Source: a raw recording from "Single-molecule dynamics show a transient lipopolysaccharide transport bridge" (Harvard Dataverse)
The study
The authors label one subunit (LptA, B, C, D or E) of the machine that carries LPS from the inner to the outer membrane, and film single molecules in bacteria (inferred to be live Escherichia coli) by TIRF, which lights only the side of each cell next to the coverslip.

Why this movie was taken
It is one of several recordings made to compare LptC motion with and without arabinose induction of LptC(G153R), a mutant with disrupted LptA binding. This is an uninduced control (no arabinose). Yellow to white: labelled LptC, the inner-membrane-anchored subunit (the file name says "JF dye"; tag and exact dye unknown). Blue: cell bodies from one phase-contrast still taken about 29 s earlier and repeated in every frame, so it cannot show change and may be offset. Single panel; 150 frames, 0.10 s apart, 0 to 15.2 s, the start of a 51 s recording. No stimulus. Spot-rich 30.7 µm crop, 0.080 µm per pixel, smoothed, static background subtracted, fixed contrast; brightest objects saturate, no bleach or drift correction. Spots can vanish by bleaching, blinking or leaving the lit zone; some may be dye on the glass.

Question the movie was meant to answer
How do LptC spots behave over time, and where do they lie relative to the cells, when the mutant is not induced?

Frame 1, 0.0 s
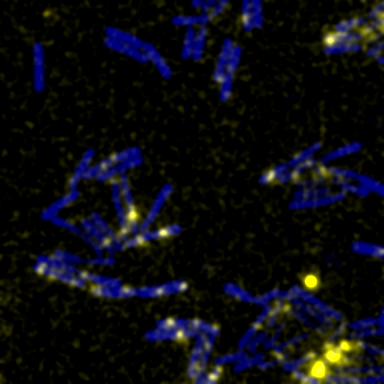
Escherichia coli builds LPS at its inner membrane and must carry it across the aqueous periplasm to the cell surface. In other work, LptB2FG, an ATP-driven transporter, extracts LPS and passes it to LptC, whose single membrane helix anchors a periplasmic domain. LptC hands LPS to LptA, which bridges to LptDE in the outer membrane. An LptC joined to a complete bridge should be tethered and move little, whereas an unbridged one should diffuse within the inner membrane. The recording follows labelled LptC without induction of the LptA-binding mutant, giving the baseline for that comparison.

At the start, labelled LptC appears mostly on the rod-shaped cells, as discrete spots over a fainter haze. Several neighbouring cells in the curved chain carry rows of spots along their length, including near poles, while other cells show almost none. That unevenness could reflect labelling, expression or how closely each cell lies to the glass. The haze may come from mobile or out-of-focus molecules, though one frame cannot show mobility. The saturated object lying off the cells is probably dye or debris on the glass, and the very bright ones in the densest cluster are too intense to treat as single LptC molecules.

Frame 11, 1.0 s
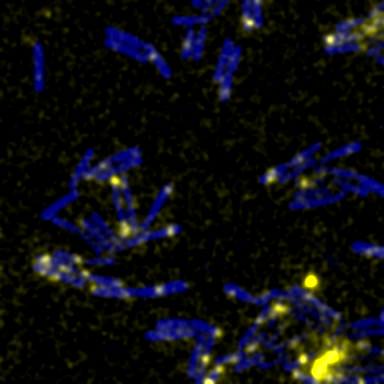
LptC is showing two behaviours within one second, as expected if some molecules are tethered and others are diffusing in the inner membrane. In the end cell of the curved chain, one spot holds its place throughout, while its neighbour at the cell tip fades by about 0.5 s. Spots near the outer poles of two other groups also persist. These steady molecules could be LptC held in complete bridges, although dye stuck to the glass beneath a cell would look the same.

Elsewhere the pattern rearranges within a few tenths of a second. Where several cells meet above the chain, a bright spot is gone by 0.2 s and others shift or appear, with one building up at the far end of a paired cell late in the interval. Diffusion into or out of the lit zone could explain this, but so could blinking or bleaching.

The off-cell object stays fixed, which supports dye or debris on the glass and argues against stage drift. The saturated cluster changes shape, so at least part of it is not fixed.

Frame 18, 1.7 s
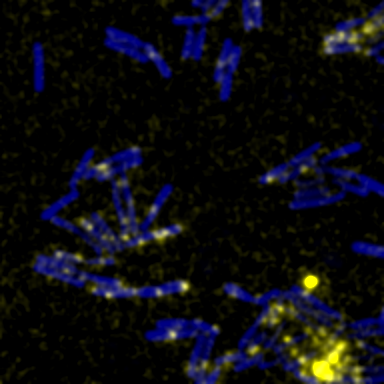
LptC keeps redistributing on most labelled cells: some molecules that looked tethered prove short-lived, while others stay. The spot near the upper end of a narrow cell in the fan-shaped group holds position until about 1.2 s, then dims and is gone by 1.7 s. The spot at the corner of the bent group below the chain brightens at 1.1 to 1.2 s, then weakens. Such brief stops could be LptC held transiently by partners, but bleaching or a molecule rounding the cell out of the lit zone would end them the same way.

Signal also returns where it had faded. The tip of the chain's end cell is bright again by 1.4 s, and more spots appear in the lower fan cells. Bleaching alone cannot explain these gains, so blinking or arrival by diffusion is needed.

The inner spot of the chain's end cell and the outer pole of the right-hand group are still lit at 1.7 s, each within about 0.2 µm of its starting place. These LptC molecules remain candidates for stable bridges, although dye on the glass is not excluded.

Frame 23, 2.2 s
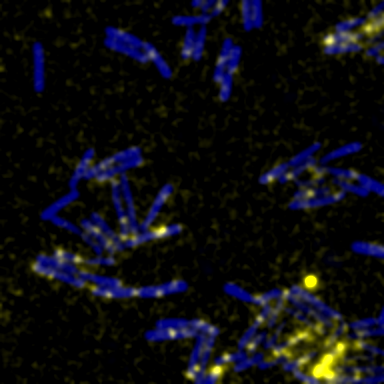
LptC now shows a fixed and a mobile population side by side. The inner spot of the chain's end cell and the outer pole of the right-hand group have both kept their places for 2.2 s, and in the horizontal arm of the bent group a third spot stays put for the whole half second while its brightness varies. These fit LptC held by bridges, though dye on the glass remains possible. In the right-hand cell of the fan group, a spot brightens sharply by 1.9 s, dims at 2.1 s and is bright at nearly the same place at 2.2 s. Blinking of a held molecule would explain this, as would a second LptC arriving.

Elsewhere LptC moves. The signal at the tip of the chain's end cell weakens, appears slightly inward at 2.1 s and is gone by 2.2 s, which suggests diffusion away from the pole but does not exclude bleaching. The right-hand group gains spots on its initially dim lower cell, and the junction beside the dense group gains one. Other inner-membrane proteins diffuse at 0.13 to 0.4 µm² per second [PMC4276291], or a few tenths of a micrometre per 0.1 s frame, enough for this local reshuffling.

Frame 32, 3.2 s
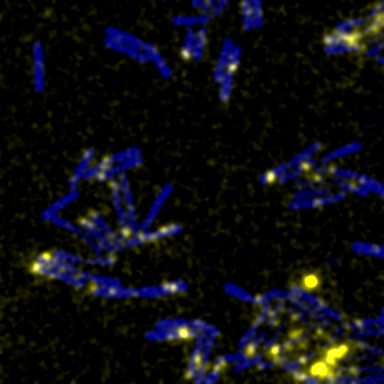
LptC is exchanged at some sites and held at others, with stops from a few tenths of a second to more than 3 s. In the chain's end cell, the inner spot present since the start vanishes between 2.2 and 2.4 s without moving first. Such an abrupt loss fits one or a few LptC bleaching or leaving the lit zone, so its stop of about 2.3 s is a minimum. In the horizontal arm of the bent group, the possible bridge-bound spot dims at 2.4 s but is bright near its place again at 2.8 to 3.1 s. A second bright spot appears about 1.2 µm further along the arm at 3.0 to 3.2 s. Both are lit together at 3.1 s, so this is another LptC, not release of the first. The bright spot in the right-hand fan cell fades by 2.7 s.

The outer pole of the right-hand group has stayed occupied since 0.0 s and brightens from 2.9 s, as if more LptC joined the molecule there. Signal also builds at the chain's broad end and, from 2.4 s, in the outer half of its end cell. These gains probably reflect mobile LptC arriving in the lit zone, though blinking remains possible and does not require polar binding sites.

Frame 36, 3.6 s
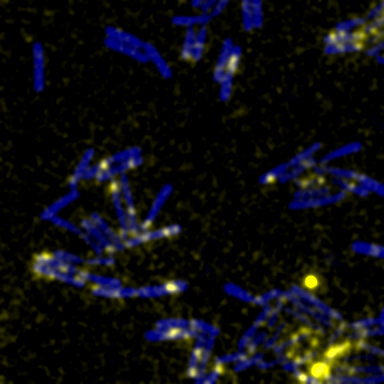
LptC alternates between spreading along the membrane and settling at one place, and the horizontal arm of the bent group shows the spreading most clearly. Its compact spot at 3.2 s becomes a streak along the arm from 3.3 to 3.5 s, which contains two or three separable spots, one of them at the older stopping site. By 3.6 s they have merged into a dimmer patch between the two starting places, about 0.8 µm from the 3.2 s position. At least two LptC molecules therefore share the arm. The newer one is mobile, while the older one could still be held in a bridge.

In the chain's end cell, signal sharpens from a broad patch at 3.4 s into a bright spot that stays put through 3.6 s. Signal has centred within about 0.2 µm of this place since about 2.5 s, so an LptC already staying there, joined at times by others, is likelier than a new capture. The right-hand group's outer pole keeps its position but dims, which bleaching or departure of one of several molecules could explain. In the dense group, two bright spots disappear one after the other, and the saturated patch partly weakens.

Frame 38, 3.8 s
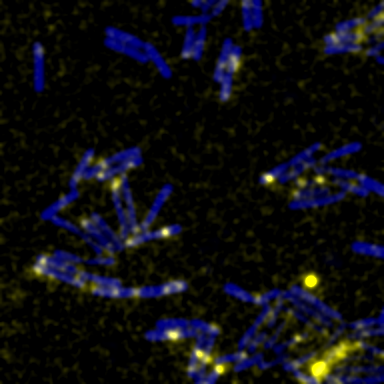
LptC keeps switching between compact and spread-out states, and the long gathering in the chain's end cell now ends. Its bright spot stretches along the cell axis at 3.7 s and is reduced to two dim patches by 3.8 s, about 1 µm apart. LptC had stayed near this place since about 2.5 s, so the stop lasted roughly 1.2 s, with more than one molecule probably involved. The spread before loss favours release and diffusion, although bleaching could add to it.

In the horizontal arm of the bent group the reverse occurs: the diffuse patch condenses at 3.7 s into a bright spot that stays nearly in place at 3.8 s. LptC is therefore again concentrated near the earlier stopping site, perhaps held by a partner, though two frames cannot separate binding from slow diffusion. The right-hand fan cell's signal also gathers into one spot, and the right-hand group's outer pole brightens again at the place it has held since the start.

In the dense group, a cluster of spots thins to mainly one within 0.2 s. Such a collective loss favours movement or loss of focus over independent bleaching.

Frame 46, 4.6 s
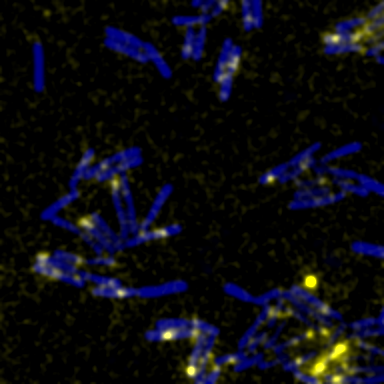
LptC stays mobile in many cells, but several places keep gathering or holding it. In the horizontal arm of the bent group, the compact spot spreads at 3.9 s and is a dim patch by 4.1 s. A bright spot forms again at 4.5 to 4.6 s, roughly 0.5 µm from the 3.8 s position, and a second, weaker one appears about 2.2 µm further along. The return could be one LptC recaptured after diffusing, or another arriving. Blinking alone explains it poorly, because the signal spreads before it dims and then returns displaced.

On the left side of the fan, a spot sharpens at a cell's outer end by 4.2 s and remains there, slightly broader, at 4.6 s. The right-hand group's outer pole is occupied throughout. Both are consistent with partner binding, though slow polar diffusion or stuck dye would look similar. The right-hand fan cell's spot instead spreads into a streak.

The chain's end cell is nearly empty by 4.5 s, and the spot beside the dense group, in place since about 2 s, is lost by 4.2 s, through bleaching or LptC leaving the lit zone. In the dense group, the saturated patch resolves into two bright foci, supporting several emitters there.

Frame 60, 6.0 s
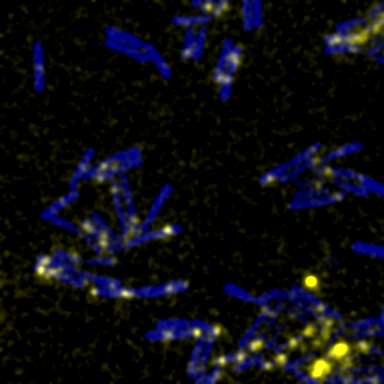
LptC now occupies several stops longer than a second. In the horizontal arm of the bent group, the spot stays within about 0.2 µm of one site from 4.6 to 6.0 s. It dims at 5.5 to 5.6 s, flashes bright again at 5.7 s and weakens. A second spot in the same arm, about 2.3 µm away, holds within 0.1 µm over nearly the same time. At that group's corner, another holds its place from about 5.3 to 6.0 s. The outer pole of the right-hand group and one place on the fan's top cells have been occupied since the recording began, about 6 s. Such stops suit LptC bound to a bridge. Dim intervals within them could be blinking or exchange of visitors, and dye on the glass could mimic the steadiest.

Other LptC keeps moving. The chain's end cell regains a spot by 4.8 s, is nearly empty at 5.3 s, then refills. Bleaching alone therefore cannot explain its emptiness. Two isolated cells that had looked dark each show a brief faint signal, so they may carry a few labelled LptC molecules.

In the dense group, both saturated foci stay in place while weaker spots rearrange around them; the foci may be aggregates or stuck dye.

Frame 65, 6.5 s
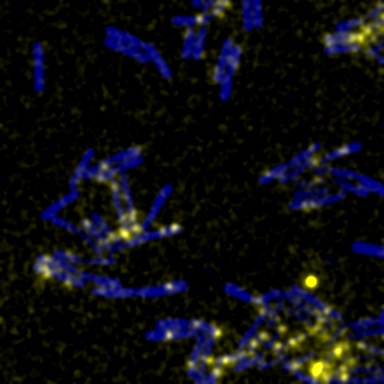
LptC leaves one of its longest stops in this interval and settles at others. At the outer pole of the right-hand group, the spot in place since 0.0 s is compact at 6.4 s and only a dim, displaced smear at 6.5 s. A stop of about 6.4 s suits LptC held in a complete bridge, and the displacement argues against dye fixed to the glass. In a small T-shaped group, signal shifts about 0.4 µm between 6.1 and 6.2 s, then stays at one point from 6.3 s, as if a diffusing LptC had been captured. A second fixed spot begins at the edge of the chain's broad end at about 6.3 s. At the corner of the bent group, the spot first seen at about 5.3 s stays through 6.5 s.

In the dense group, the upper saturated focus shrinks and dims steadily while the off-cell object stays constant, so an illumination change is unlikely. Several LptC molecules may be dispersing, or a cluster of dyes bleaching.

Elsewhere, the right-hand fan cell's signal separates by 6.2 s into two spots, one near the tip, while signal builds at the fan's base. The junction beside the dense group is occupied again from about 6.2 s.

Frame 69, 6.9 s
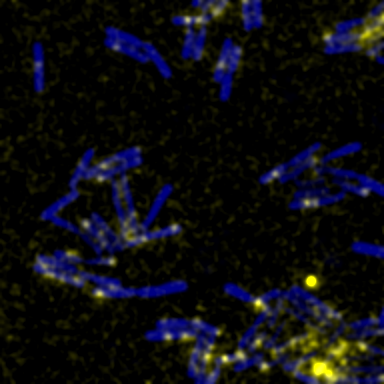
LptC is released from some stops while others hold. At the outer pole of the right-hand group, signal reappears about 0.5 µm inward from its old place at 6.7 to 6.9 s and wanders there, more like a released LptC diffusing nearby than a bleached one, though a second molecule is possible. At the corner of the bent group, the spot held since about 5.3 s weakens from 6.6 s and is barely visible at 6.8 s, with only a faint signal left at 6.9 s. That stop lasted roughly 1.4 s. Release from a partner or bleaching could end it, and the gradual loss would fit several molecules overlapping there. The fixed spots in the T-shaped group and at the edge of the chain's broad end stay lit.

At the junction beside the dense group, signal stretches into two lobes at 6.7 to 6.8 s, then gathers into one bright spot, as if mobile LptC is accumulating or being briefly captured.

Signal thins at the fan's base and the chain's end cell, while the fan's lower-right tip keeps a dimmer spot. In the dense group, the upper focus becomes diffuse, favouring dispersing molecules over a fixed aggregate.

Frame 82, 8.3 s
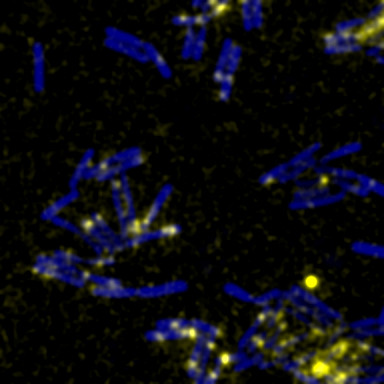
LptC again mixes free movement with stops, and the horizontal arm of the bent group changes over. The outer site used on and off since about 1.6 s empties at 7.2 s, while signal about 2 µm further along is compact by 7.5 s and stays within roughly 0.4 µm through 8.3 s. That fits LptC tethered in a bridge for about a second, but the slight wandering also allows slow diffusion or successive visitors. The spots in the T-shaped group and at the edge of the chain's broad end hold their places for the whole interval, about 2 s since they formed, so they are stronger candidates.

The gathering at the junction beside the dense group is temporary: its spot persists until 7.3 s, is lost by 7.5 s, returns faintly at 7.9 s and is gone again. Between the bent and dense groups, a spot dims and then brightens sharply at its earlier position by 8.3 s. Repeated capture of LptC or blinking of a fixed dye could explain that.

The right-hand group's lower cell loses its paired spots by 7.3 s as the outer pole brightens, then weakens again. These lie on apparently separate cells, so this is probably independent turnover, not transfer.

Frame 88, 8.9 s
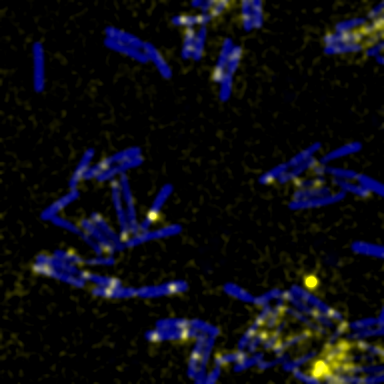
LptC leaves several of its slower sites within a few tenths of a second, so this interval is mainly one of turnover. In the horizontal arm of the bent group, the candidate bridge-bound spot broadens along the arm at 8.4 s and dims, and by 8.5 to 8.9 s its signal lies about 0.6 µm toward the arm's outer end. Its stop thus ended after a little over a second, by movement and not by bleaching alone. At the outer end of the same arm, another spot brightens from 8.4 s and stays. The bright spot between the bent and dense groups fades within about 0.2 s, through release, blinking or bleaching.

Other sites become occupied. In the bent group's descending arm, a spot brightens at 8.4 s and holds for about 0.3 s before weakening, a possible brief capture. In the fan's slender upper-right cell, signal condenses sharply at 8.9 s, as the tip of the neighbouring right-hand cell empties; these are separate cells, so transfer is unlikely. At the right-hand group's outer pole, LptC is back within about 0.2 µm of its former place from 8.6 s.

Previously dim cells along the dense group's upper edge gain discrete spots, probably mobile LptC entering the lit zone.

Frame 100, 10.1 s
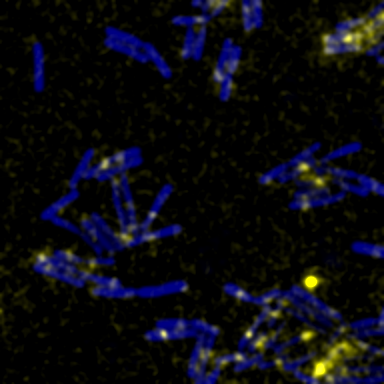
LptC shows its clearest movement so far in the horizontal arm of the bent group. The spot that left its stop moves steadily toward the arm's outer end, about 1.7 µm between 8.9 and 10.1 s, and stays compact on the way. In the short cell leading into the dense group, signal appears near the outer end at 9.5 s and lies about 0.6 µm further inward by 10.1 s. With so little other signal there, this is probably one LptC, or very few, diffusing in the inner membrane; a complete bridge would hold it more tightly. In the arm, either one molecule drifts by chance in one direction or neighbours replace each other.

The fan's slender upper-right cell instead keeps one spot within about 0.2 µm from 8.9 to 10.1 s, bright and dim by turns. This fits a held LptC that blinks. The right-hand group's reoccupied outer pole holds until 9.8 s and is lost by 10.0 s. The chain's end cell holds signal until 9.7 s, then loses most of it.

The dense group's upper-edge spots thin out, while two interior spots strengthen in the right-hand group. The dense group's remaining saturated focus stays fixed, consistent with an aggregate or stuck dye.

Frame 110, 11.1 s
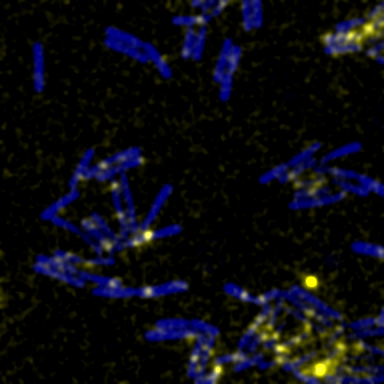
LptC diffuses back and forth in the short cell leading into the dense group. Its dimming spot drifts outward again by 10.4 s, brightens near the outer end at 10.5 to 10.6 s and lies about 0.8 µm further inward by 11.1 s. Steps in this cell correspond to roughly 0.2 µm² per second, within the range of other inner-membrane proteins [PMC4276291], as expected of one LptC, or of very few, not held in a complete bridge.

Other sites empty. The bright spot in the bent group's horizontal arm moves a little further outward, spreads and is lost by 10.8 s, and the right-hand group's two interior spots give way to near darkness, then weak scattered signal. The spot in the fan's slender upper-right cell, in place since about 8.5 s, weakens after 10.5 s. One dense-group spot stays nearly fixed until 10.4 s, then disperses or bleaches.

New stops form at the inner end of the right-hand fan cell from 10.8 s and at the inner end of the chain's end cell from 10.9 s. Both persist at 11.1 s, too briefly to call them bridges. The fixed spots in the T-shaped group and at the edge of the chain's broad end, by contrast, have lasted almost 5 s.

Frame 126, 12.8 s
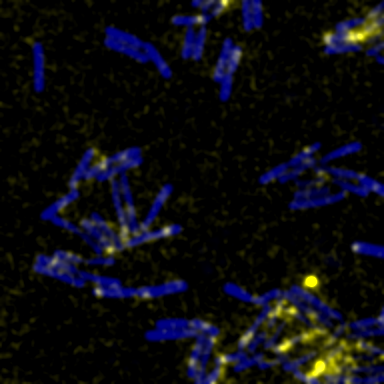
LptC again gathers and disperses within half a second, most clearly at the apex of the dense group. Weak signal there at 11.9 s becomes two compact, bright spots by 12.4 s, then several dimmer patches by 12.8 s. Mobile LptC pausing and moving off would produce this sequence, and the spread into patches argues against bleaching alone.

The stop at the inner end of the right-hand fan cell proves longer. Signal returns to that site, with varying brightness and brief gaps, until 12.2 s, then is largely gone by 12.4 s, about 1.4 s after it formed. That suits an LptC held in a bridge, though the gaps also allow successive visitors. Signal about 1.5 µm outward along the cell at 12.8 s could be the released molecule or another. At the inner end of the chain's end cell, the other recent stop dims after 11.8 s but is still lit near its place at 12.8 s, nearly 2 s after it formed. The short cell leading into the dense group empties as its spot fades near the inner end.

The dense group's saturated focus changes shape slightly from frame to frame but stays in place, so an aggregate, stuck dye or a tightly held cluster of LptC all remain possible.

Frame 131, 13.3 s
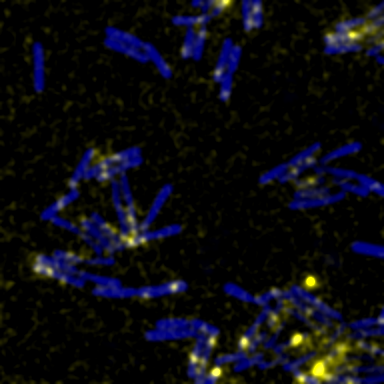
LptC settles into a few compact spots while more mobile signal thins around them. On the dense group's left arm, a streak draws into a tight spot by 13.1 s and holds there through 13.3 s, consistent with diffusing LptC being captured, perhaps by a bridge, though 0.2 s is too short to tell.

Inside the dense group, one spot stays put until 13.0 s. At 13.1 s it fades, and a spot already faintly present about 2 µm away brightens. Both were lit together before, so these are different LptC molecules, not one hop. The apex patches disperse further.

The right-hand fan cell loses its outward signal by 13.1 s as the fan base brightens, but several cells meet there, so return of the same LptC is uncertain. The nearly dark cell at the right edge loses its pole spot between 12.9 and 13.0 s; such an abrupt loss fits one or few LptC bleaching, blinking or leaving the lit zone.

The long stops continue: the T-shaped group's spot has not moved for about 7 s, and the inner end of the chain's end cell stays occupied.

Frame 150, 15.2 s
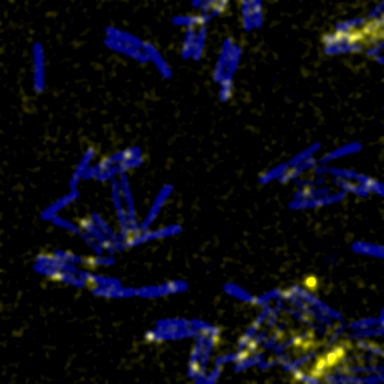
LptC keeps pausing and dispersing to the end of this segment, while a few molecules stay fixed. The apparent capture on the dense group's left arm was brief: its spot fluctuates and is gone by 13.9 s. The group's interior spot lasts until about 13.9 s, then breaks into patches, as expected if several LptC molecules disperse.

At the outer end of the bent group's horizontal arm, LptC is bright at 14.1 s, lost at 14.4 s, holds within about 0.2 µm from 14.6 to 15.1 s and lies about 0.5 µm nearer the tip at 15.2 s, so it is paused, not anchored. A steadier stop forms at the fan's base from 13.5 s. The fan's top cells lose most of their long-held spot after 13.4 s, but the T-shaped group's spot has stayed put for about 9 s. The short cell entering the dense group gains a pole spot at 14.3 to 14.6 s, then loses it.

The dense group's saturated focus becomes a row of foci about 3 µm long as other signal builds along that line, so many labelled LptC probably redistribute along one cell. The off-cell object also dims, so some late fading is not biological. Without induction, LptC thus looks mobile in part, with stops from tenths of a second to about 9 s, but these do not prove bridge binding.

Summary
In other work, E. coli LptB2FG extracts LPS from the inner membrane, and LptC passes it to LptA, which bridges to LptDE in the outer membrane. Bridged LptC should be held nearly still, while unbridged LptC diffuses.

Here, labelled LptC lay mostly on cells and showed both behaviours. Many spots spread, dimmed and re-formed within tenths of a second. In a nearly dark short cell, signal moved back and forth, shifting about 0.8 µm between 10.6 and 11.1 s, and in the bent group's horizontal arm one spot moved about 1.7 µm from 8.9 to 10.1 s. Other spots stayed within about 0.2 µm for seconds: about 6.4 s at the right-hand group's outer pole (from 0.0 s), about 9 s in a T-shaped group (6.3 to 15.2 s), most of 0.0 to 13.4 s on the fan's top cells, and about 2.3 s in the chain's end cell. These fit bridge binding but do not prove it. In-cell signal fell by roughly a fifth, but the off-cell object dimmed too, so this is bleaching or imaging loss. The dense group's saturated signal ended as a row of foci about 3 µm long.

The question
The movie answers partly. Without induction, LptC spots are a mixture: many are mobile or pause for tenths of a second, and a minority stay fixed for one to nine seconds. The frames at 0.0 to 6.5, 8.9 to 11.1 and 6.2 to 15.2 s show this best. The signal lies mainly over cells, along their length and at some poles. The separate phase still limits finer placement.

Bridged fractions and true lifetimes remain unresolved: crowding and smoothing hide identities, bleaching and blinking shorten stops, and some fixed spots may be stuck dye, since a faint off-cell spot also stayed fixed for 5 s before it vanished abruptly. On-cell spots fixed for at least 5 s numbered four here, five and two in two other uninduced recordings, and none in two induced ones. That is the direction expected if the mutant loosens tethering, but the induced fields held fewer spots and are too few for a conclusion.

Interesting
First, one site at the right-hand group's outer pole is used repeatedly. LptC stays there until 6.4 s, signal then wanders about 0.5 µm away, and the site is occupied again from 8.6 to 9.8 s within about 0.2 µm. It could mark a fixed partner such as LptDE. My confidence is moderate for the reoccupation and low for the cause, because a pole confines molecules anyway. Two-colour tracking of LptC and LptD, compared with simulated diffusion in a capped cell, would test it.

Second, one line of signal in the dense group is far brighter than most cells and rearranges (0.0, 6.0 and 15.2 s). It could be a cell with excess LptC or greater dye uptake. I am fairly confident that the signal redistributes, but not why. A viability stain and a second labelled protein would help.

Third, labelling differs greatly between cells: an isolated rod stays almost dark while others carry many spots. Uneven LptC copy number is possible, but dye entry or contact with the glass is as likely. Comparing epifluorescence totals with a constitutive tagged control would separate these.

